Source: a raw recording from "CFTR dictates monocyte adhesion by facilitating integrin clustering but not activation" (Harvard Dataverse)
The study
The authors examine whether and how the ion channel CFTR, mutated in cystic fibrosis, affects monocyte adhesion and integrins. In this assay monocytes are filmed in a flow chamber with or without the chemokine CCL2 and with 0, 10 or 50 µM CFTR inhibitor, on three experiment days.

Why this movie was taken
It is one of several fields for CCL2 plus 50 µM inhibitor (experiment of 2022-09-08), collected to compare cell behaviour under flow between conditions. 'Rolling' is the assay name, not a description of each cell. The paper describes a P-selectin and ICAM-1 coating. Monocyte source (human blood in other folders), inhibitor compound and timing, shear stress and time since flow began are not recorded; no addition during the movie is recorded. Single greyscale transmitted-light view with DIC-like relief; no fluorescence, and integrins are not labelled. Dark bands at top and bottom appear to be channel walls. Flow is right to left (inferred from motion). About 0.97 µm per pixel (inferred), 512 x 512 pixels. 200 frames, 0.3 s apart, 0 to 59.7 s; every third raw frame, so fast cells may be hard to follow. No registration or shading correction.

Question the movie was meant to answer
How do monocytes move along or stay on the coated surface under flow with CCL2 and 50 µM CFTR inhibitor?

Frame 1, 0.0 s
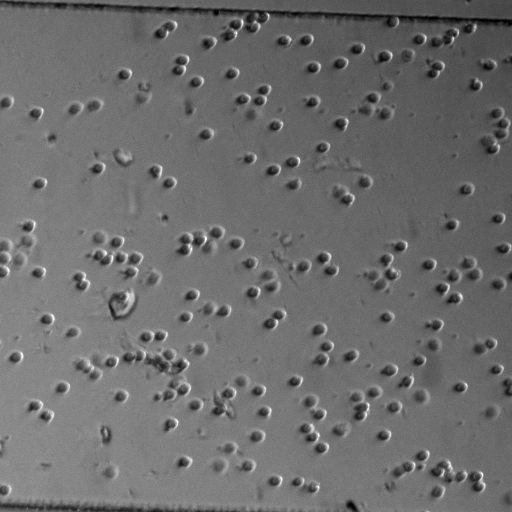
These are monocytes in a flow chamber whose floor, by the paper's description, carries P-selectin and ICAM-1, standing in for inflamed endothelium. In other work, PSGL-1 on the monocyte forms brief, force-loaded bonds with P-selectin, so the cell rolls as bonds break behind it and form ahead. CCL2 signals through CCR2 to talin and kindlin, which shift integrins such as LFA-1 and Mac-1 toward high affinity; ICAM-1 binding then arrests the cell, and spreading and crawling can follow. The experiment asks whether blocking CFTR, an anion channel, changes that hand-over from rolling to arrest; integrins are unlabelled, so their state can only be inferred from behaviour.

Well over a hundred cells already populate the surface, so accumulation began before filming. Most are compact, round and about 10–12 µm across, with little sign of the flattening or polarised shape of a crawling monocyte. Many sit in pairs, short chains or clusters, perhaps because bound cells capture passing ones, though clumps could also have arrived together or collected at debris. Paler, softer-edged cells probably lie above the focal plane or are in poorer condition. One frame cannot separate rolling from firmly arrested cells; displacement under flow will.

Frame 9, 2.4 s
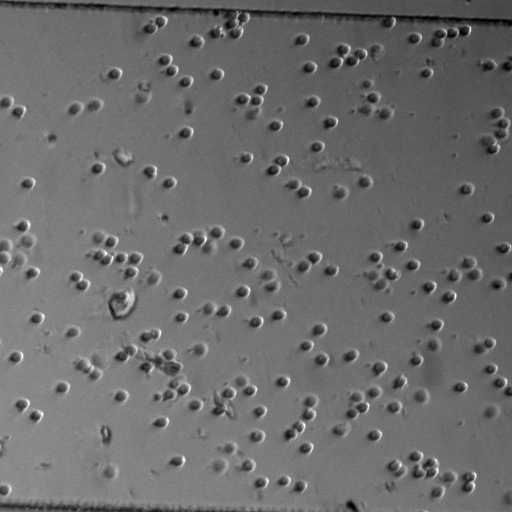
Monocytes here divide into rollers and holders, which the first frame could not show. About 80 compact cells move downstream, mostly at 2–7 µm/s with a median near 4 and a few faster, usually covering about one diameter in this interval. That steady creep is what selectin-mediated rolling would look like, with P-selectin–PSGL-1 bonds probably turning over at the contact, though the molecules are unseen.

A larger set of round cells, often right beside rollers, does not move measurably. That is consistent with integrin–ICAM-1 arrest, though selectin bonds alone could pause a cell this briefly. Pairs come apart when one cell rolls off and its partner stays, so at least some clusters are rollers passing attached cells rather than stable aggregates. One cell leaves a pale neighbour quickly, then slows near a stationary one.

The earlier focus explanation weakens: most pale, soft-edged cells hold position, so they are probably attached, and perhaps flattened or damaged. Arrest therefore occurs alongside rolling here, but the inhibitor's effect needs the other conditions.

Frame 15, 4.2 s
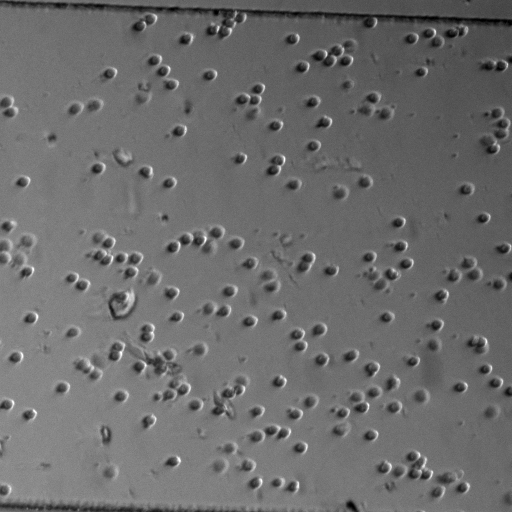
The monocytes keep exchanging between flow, rolling and holding, and the rolling is uneven. Most rollers creep at roughly 2–7 µm/s, but one in a short chain jumps about 17 µm past its slower neighbour within 0.3 s, then creeps again next to a stationary cell. Such a hop is what you would expect if its last load-bearing bonds broke and new ones, probably P-selectin–PSGL-1, caught it downstream.

Elsewhere a cell appears just downstream of a held monocyte between 2.4 and 2.7 s, then brakes from about 20 to 3 µm/s within a second. In other work, attached leukocytes help capture passing cells; that could explain this arrival, although a fast roller from upstream would look the same.

Many round cells have still not shifted, which favours arrest over a brief pause but does not prove integrin engagement. Two pale cells do drift downstream, so paleness alone does not mark attachment.

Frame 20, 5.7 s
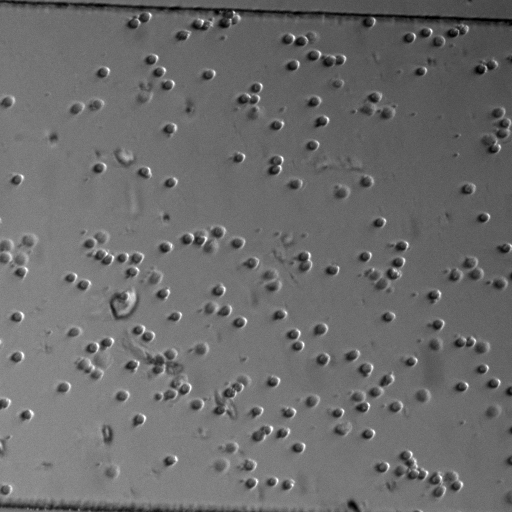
The monocytes' attachments to each other are giving way as readily as those to the floor, so many clusters are only temporary neighbours. Two compact cells peel from a pale one at about 8–10 µm/s while it stays put. In a cluster near the upper wall, a compact cell and a pale companion apparently leave together and reappear beside a slower roller roughly 35 µm downstream, mostly in a burst after 5.1 s. They probably broke free and were recaptured, although 0.3 s sampling leaves their identity uncertain.

Beside the debris strand, the lower cell of a rolling pair quickens through 4.8 s, hops about 12 µm past a pale, faint disc between 5.1 and 5.4 s, then slows to about 3 µm/s. Its upper partner keeps its slower pace. Release and recapture therefore interrupt an ongoing roll, as expected when only a few selectin bonds carry the load. Neighbouring holders remain in place, apart from a small shift shared across the field, and stay round: there is adhesion without visible spreading or crawling.

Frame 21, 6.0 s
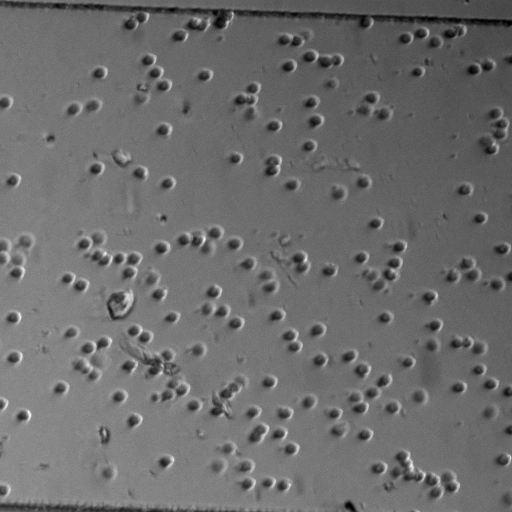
The monocytes keep rolling in small, uneven steps, with no large release or new capture that I can confirm. After allowing for a shift of about 2 µm shared by cells and debris, most cells stay put over these 0.3 s, while a minority advance some 2–4 µm downstream, or about 7–13 µm/s. In one pair near the upstream edge, the leading cell pulls away while its partner barely moves. In a pair toward the lower wall, the upstream cell instead closes on its slower neighbour until they overlap. Neighbours in the same flow thus move differently, probably because each has a different number of load-bearing bonds.

The change in cell shading is a focus change: floor debris sharpens as cell rims soften, so it is not evidence of activation or spreading. Pale cells stay soft-edged as that debris sharpens, which weakens the earlier suggestion that they are flattened; poor condition remains possible.

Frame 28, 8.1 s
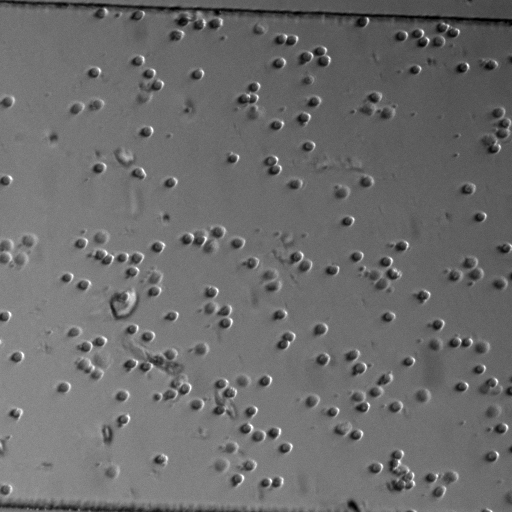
The monocytes now show the three outcomes of losing a bond: continued rolling, a short hop with recapture, and outright loss. One cell that has been creeping at about 3–4 µm/s since 6.0 s smears downstream at 7.8 s and is gone by 8.1 s, so a slow, steady roll does not protect a cell from detaching. Nearby, the upper cell of an overlapping pair jumps about 8 µm between 7.5 and 7.8 s, then slows again as its partner stays. The likely difference is whether new bonds, perhaps P-selectin–PSGL-1, form before flow carries the cell off.

Allowing for the shared shift, rollers mostly average about 2–7 µm/s over this interval, while many neighbours keep their places. One roller ends up against a held cell. In the cluster by the lower wall, several cells move downstream after 7.5 s and gather beside floor debris, so crowding there may partly reflect obstruction rather than integrin arrest. A pale cell also drifts at about 12 µm/s. The sharper rims follow refocusing, and holders remain round.

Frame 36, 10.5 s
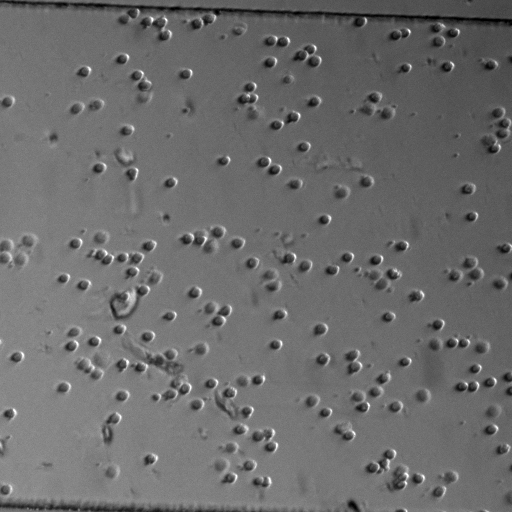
The monocytes keep rolling past others that hold, and attachment still fails abruptly. A round cell lodged against the curved debris, where it has not moved since the start, stays put through 9.6 s. By 9.9 s a cell touches a held monocyte roughly 13 µm downstream, and by 10.2 s it too is gone. It was probably the same cell, released, briefly caught and then lost. Debris may have sheltered or propped it, so its long hold need not have been integrin-mediated. In a midfield pair, one cell smears and disappears between 8.4 and 9.0 s while its partner creeps on, as if too few bonds replaced those it lost.

Debris stays fixed this time, so cell displacements can be read directly. Rollers mostly average about 2–6 µm/s, consistent with continued selectin bond turnover. One slides away from a touching neighbour that does not move, and another reaches the ring-shaped debris. The crowd near the lower wall loosens as several cells move on, so that congestion is at least partly temporary. Many other cells have not shifted over these 2.4 s and remain round. Firm arrest is plausible for them, but there is still no visible spreading.

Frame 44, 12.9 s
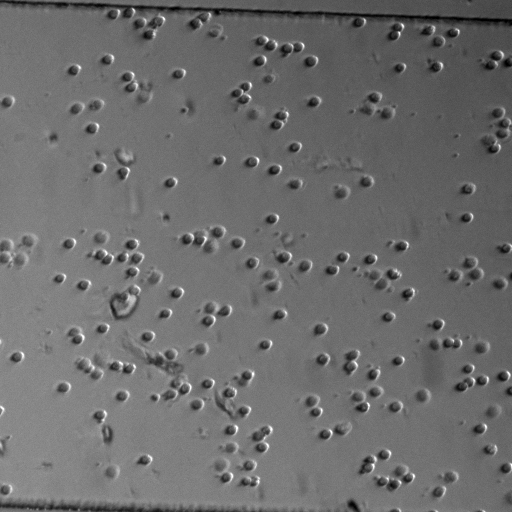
The monocytes span a continuum from brisk rolling to firm holding, and single rollers shift along it. One midfield cell travels about 50 µm in 2.4 s and speeds up, from roughly 15 to 30 µm/s, as though its bonds were too few or too short-lived to brake it; most rollers manage only 2–7 µm/s. Another, upstream of the ring-shaped debris, slows from about 10 to 4 µm/s with no obstacle visible, which could reflect more selectin bonds or early integrin engagement.

The cell that reached that ring creeps about 8 µm past its rim, so contact delays it without arresting it. Near the lower wall, a compact cell leaves its pale, stationary neighbour after 12.0 s. Elsewhere, a slow roller that has just passed a pale, fixed cell disappears between 11.4 and 11.7 s, and an upstream roller then closes on the vacated spot.

Two pale cells near the upper wall roll at about 7–10 µm/s. Many others keep their places and stay round, so the holding population persists without visible spreading.

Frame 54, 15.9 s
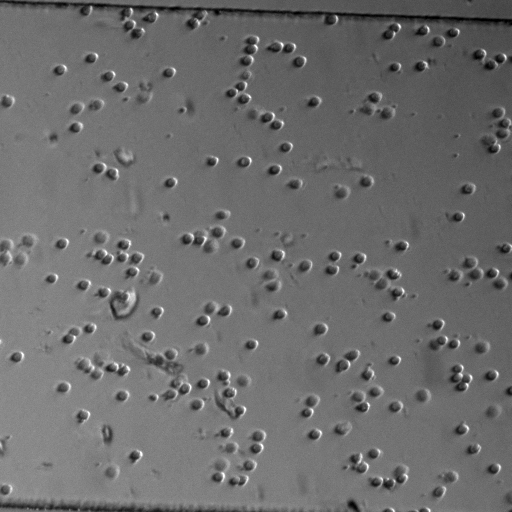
The monocytes keep rolling at a broadly similar pace, and held cells act as temporary gathering points. Near the upstream edge, three compact cells roll 10–16 µm (about 3–5 µm/s) and close up around a neighbour that does not move. This makes a tight cluster from independent movers, so the crowding need not mean cell–cell binding or integrin arrest.

A round cell enters past a pale, stationary one after 13.8 s and rolls on at about 8 µm/s without a clear pause, so contact with a held cell does not always slow a roller. Nearby, a touching pair stays almost still until 15.6 s, then its leader moves onto a pale cell and the two separate. That hold ends without visible spreading, as expected if selectin bonds or weak integrin contacts carried the load.

Elsewhere, most rollers average about 1.5–6 µm/s, with one quick midfield cell near 16 µm/s, while many round cells remain fixed.

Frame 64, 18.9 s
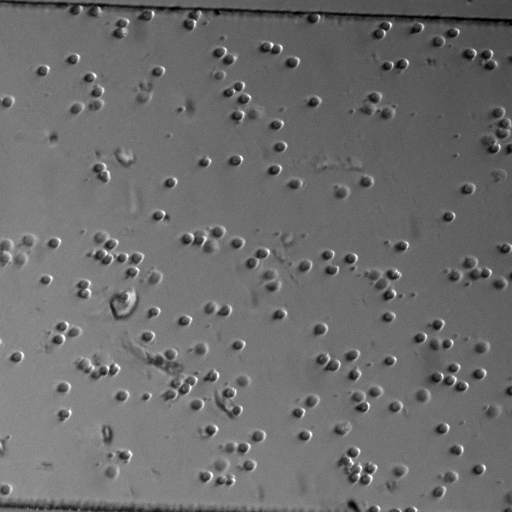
The monocytes keep separating and regrouping according to how fast each cell rolls. The tight group near the upstream edge, apparently the one that closed up last interval, now comes apart: its lowest cell does not move, while two others roll about 16–19 µm downstream and a third only about 4 µm. The leader moves mostly between 16.5 and 18.3 s, then slows. This strengthens the view that such clusters are rollers delayed at a held cell, without durable cell–cell bonds.

Near the lower wall, cells leave the debris uncovered and gather again downstream around slower neighbours, so obstruction there was temporary. In the long midfield chain, the upper cells roll away while three lower ones hold; a nearby roller passes a stationary pale cell at about 10 µm/s. The fastest tracked roller covers about 60 µm, slowing late, perhaps through more selectin bonds or contact with a debris speck. Many other cells remain fixed and round, compatible with integrin arrest but still without visible spreading.

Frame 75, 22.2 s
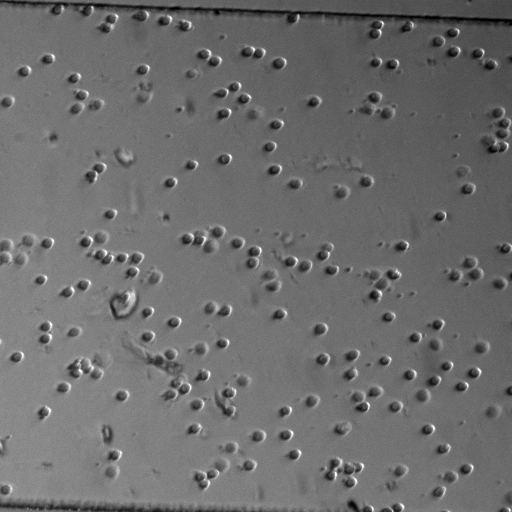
The monocytes keep rolling, mostly at 1.5–6 µm/s with one outlier near 14, and one row of touching cells shows how release upstream can crowd those downstream. Near the lower-left debris, this row changes little until 20.4 s. By 21.0 s its upstream members have advanced, some by about 15 µm, and piled onto pale cells that do not move; the group loosens by 22.2 s. Probably a few load-bearing bonds failed and the freed cells ran into attached neighbours. Their departure uncovers a broad, faint disc that has kept its place beside the row since the first frame, perhaps a flattened or dead cell.

Another monocyte creeps at about 4 µm/s toward a pale cell, passes it near 18 µm/s between 21.0 and 21.6 s, then slows, as selectin bond loss and replacement would predict. The chain beside it never moves. In the pair near the ring-shaped debris, one cell rolls about 16 µm away as its partner holds. Other holders also remain round, so arrest is plausible but spreading still is not evident.

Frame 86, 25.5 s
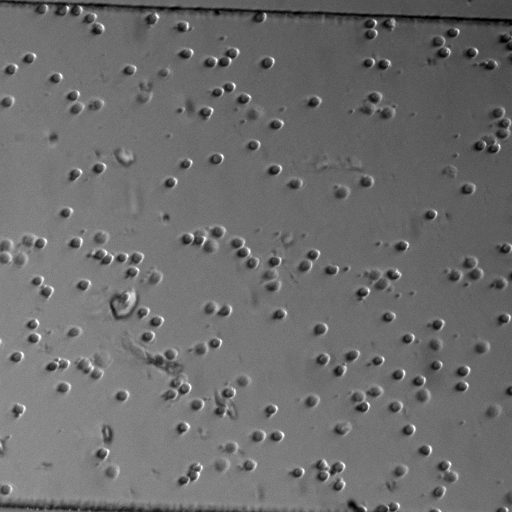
The monocytes keep exchanging: some lose the surface as rollers enter upstream, and a stationary set remains between them. One slow roller near the lower wall creeps about 10 µm by 24.9 s and is gone by 25.5 s. The upper cell of a midfield pair disappears between 22.2 and 22.8 s while its partner rolls on. Neither shows a clear recapture nearby, so slow rolling does not reliably lead to arrest; their remaining bonds probably failed before others formed.

Other rollers brake more evenly. One downstream covers about 40 µm at a nearly constant 12–13 µm/s, consistent with balanced selectin bond formation and loss. From the row that bunched earlier, two cells advance about 13–19 µm, much of it in one step by 22.5 s, leaving two pale cells and the faint disc in place. At the upstream edge, a roller waits about 3 s behind a held cell, then slips over it by 24.9 s and rolls on while the holder stays. The chain above the ring-shaped debris, a midfield row and several isolated cells have not moved. Their persistence strengthens the case for firm adhesion, but they remain round, without visible spreading.

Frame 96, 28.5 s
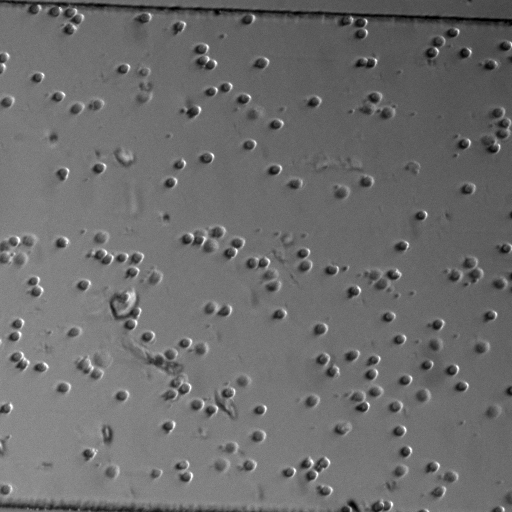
The monocytes keep shifting between braking, release and recapture. Near the lower-left debris, two touching neighbours barely move until 26.1 s. The upper one then smears and by 27.0 s lies downstream of the other, so it probably leapt about 25 µm past a partner that moved only about 6 µm, although both hopping together would look similar. The leader then creeps up to a held cell. Load-bearing bonds probably failed and re-formed, perhaps P-selectin–PSGL-1.

Beside the ring-shaped debris, one cell rolls at about 15 µm/s, slows to 4 µm/s, then speeds up again as its lower neighbour holds. Four clustered cells near the lower wall instead advance together, by about 11–15 µm, with roughly preserved spacing. Matched rolling or cell–cell contacts could explain this, so my emphasis on independent movers may not fit every cluster.

A midfield-row cell that has been creeping since the start also rolls about 13 µm past held neighbours without dislodging them. The chain above the ring remains fixed and round, plausibly arrested but without visible spreading.

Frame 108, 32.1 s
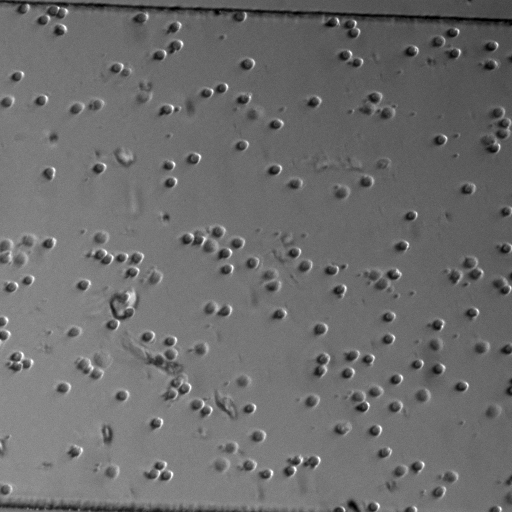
The monocytes mostly roll steadily at about 1.5–6 µm/s, while individual bonds to the floor or to neighbours still shift abruptly. Near the lower wall, one lone cell covers about 24 µm in nearly even steps, consistent with balanced selectin bond turnover. By contrast, the lower cell of a midfield pair rolls about 12 µm, brakes below its held partner and hardly moves after 30.9 s. Contact, sheltered flow or early integrin engagement could each explain that stop, and earlier pauses like it reversed.

In another pair, a roller touching a held cell from upstream slips past it in one step near 29 s, then continues at about 4–6 µm/s while the holder keeps its site. The cell beside the ring-shaped debris rolls a further 17 µm. A compact cell that had sat against the curved debris since the start begins to slide at 30.3 s and is gone about a second later, so even a half-minute hold can fail, at least where debris may have propped the cell. The lower-wall cluster now spreads unevenly, so its matched movement was temporary. The chain above the ring stays fixed and round.

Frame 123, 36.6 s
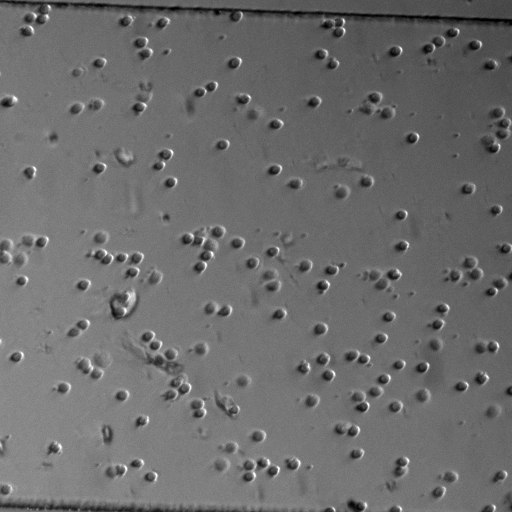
The monocytes keep switching between long holds and sudden release, and held cells slow those rolling into them. In a touching pair of compact cells in the upstream half, the lower cell barely moves until 35.1 s, creeps a little, then slips about 10 µm between 36.0 and 36.6 s as its partner stays. Near the downstream edge, two of three clustered cells disappear between 34.2 and 35.1 s, probably carried out of the field, while one remains in place. Both are consistent with a few load-bearing bonds failing.

Other cells brake. A rough-edged newcomer advances about 16 µm between 34.2 and 35.1 s, then nearly stops with no obstacle visible, perhaps through new selectin bonds or early integrin engagement. Another rolls steadily at about 5 µm/s up to a pale, stationary cell, and the cell below the ring-shaped debris moves about 29 µm to a pale neighbour. Contact alone might explain those stops. The chain above the ring remains fixed and round, without visible spreading.

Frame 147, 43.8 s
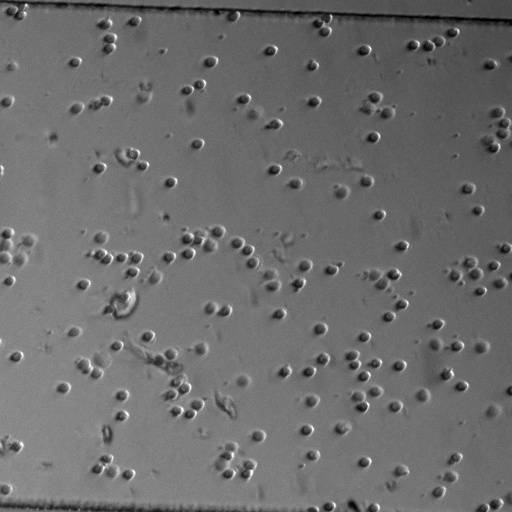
The monocytes keep rolling past holders that stay put, and most rollers average about 1.5–5.5 µm/s over this longer 7.2 s window, with a median near 3, much as before. One cell advances about 40 µm in fairly even steps past a fixed neighbour and ends beside another, as balanced selectin bond turnover predicts.

Contact with a holder can delay a roller without capturing it. In a pair toward the lower wall, one cell skirts its fixed, rough-edged partner by 37.8 s, jumps about 19 µm by 39.0 s, then creeps at 3–5 µm/s. Probably the contact sheltered or snagged it, and new bonds braked it afterwards. Another roller crosses a pale, stationary cell and slows beyond it.

Several cells from the lower-wall row regroup around a pale, fixed cell downstream. Rollers are fewer than in the first seconds, while the number of holders has hardly changed, so movers are being lost or leaving faster than newcomers replace them, without feeding arrest. The chain above the ring-shaped debris still has not moved, which favours firm arrest, but its cells stay round, without visible spreading.

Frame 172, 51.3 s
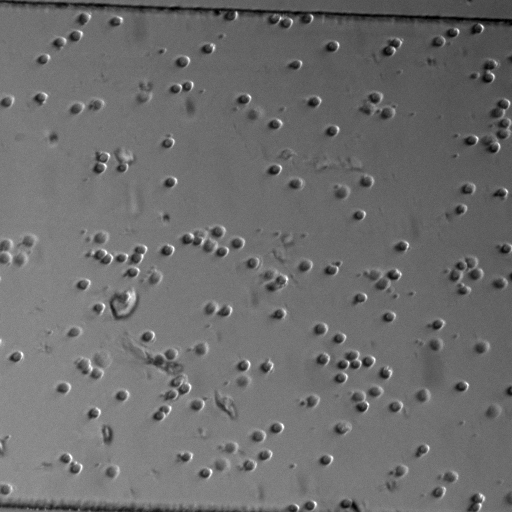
The monocytes show that some clusters do arrive as aggregates, and that floor attachment of a holder can outlast the collision. Near the upper wall at the upstream edge, a clump of at least six touching cells sweeps into view by 47.1 s and piles onto a held cell. At 48.0 s most of it breaks away as a blur, and by 48.3 s two cells sit nearer the wall, perhaps pieces recaptured there. The rest disperse by 51.3 s, leaving the held cell in place. Its floor bonds therefore bore an extra load that the clump's contacts could not, as integrin arrest would allow.

Contact elsewhere is equally temporary. Toward the lower wall, one cell closes at about 4 µm/s on a nearly stationary, rough-edged cell and touches it by 47.4 s. By 48.9 s both have moved downstream and the smoother cell appears to be ahead; by 51.3 s they are about 24 µm apart. Another roller slows from about 3 to 1.5 µm/s as it rides onto a pale pair.

The chain above the ring-shaped debris keeps its members as a roller joins it. Many isolated holders also persist, plausibly integrin-arrested, without visible spreading.

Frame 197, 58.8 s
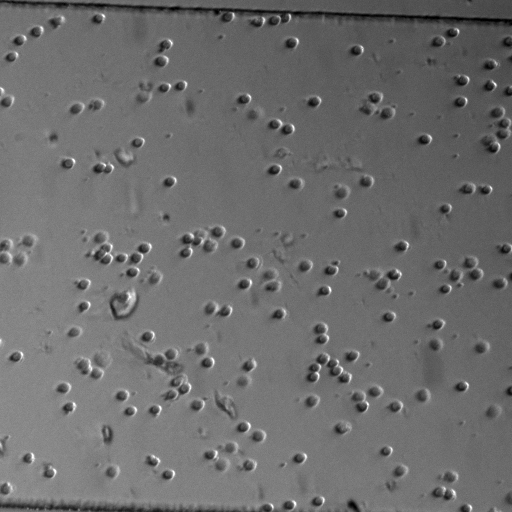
The monocytes end the movie as they have behaved throughout: rollers mostly average about 2–5 µm/s among holders that can delay them without capturing them. The roller that slowed onto the pale pair barely advances until 52.5 s, then works over it in uneven steps, emerges downstream by 56.4 s and continues at about 5 µm/s, leaving both pale cells in place. Its delay was therefore reversible, probably through contact or extra selectin bonds rather than firm arrest. Toward the lower wall, another roller passes a fixed partner at about 4 µm/s.

Contacts also turn over: the upper cell of an upper-left pair rolls off about 34 µm as another creeps up to its unmoved partner. A roller crosses the chain above the ring-shaped debris without dislodging its members. These holders, round and not visibly spread, are the best candidates for integrin–ICAM-1 arrest. Arrest thus probably persists with 50 µM inhibitor, but whether it is reduced requires the control fields.

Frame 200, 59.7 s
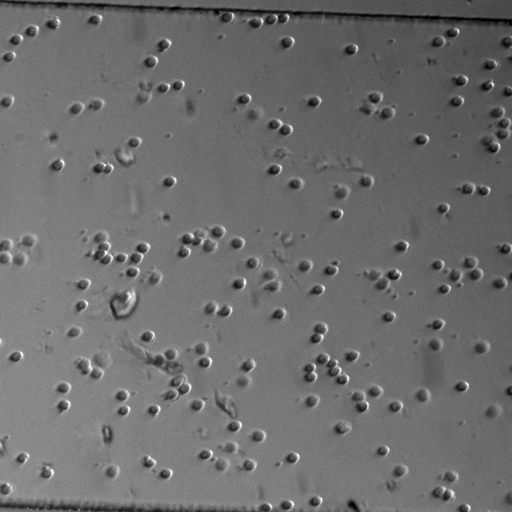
The monocytes continue the same mix of rolling and holding over these last 0.9 s, with no new capture that I can confirm. With floor debris fixed, most rollers advance at about 3–7 µm/s. One slides evenly past the lower tip of the curved debris at about 10 µm/s, and the lower cell of a touching midfield pair moves about 5 µm as its partner holds. Near the upper wall, the lower of two neighbours covers most of its 10 µm by 59.4 s, then slows. Another, in the downstream part of the field, moves little until 59.1 s, and most of its 10 µm comes after that. Such brief changes in speed fit a handful of selectin bonds breaking and being replaced.

In the chain above the ring-shaped debris, the five original members stay fixed while a visiting roller creeps about 2 µm along it, so the chain still looks like a row of good arrest candidates. They are still round: this field shows durable adhesion alongside reversible rolling, but no visible progression to spreading or crawling within the minute filmed.

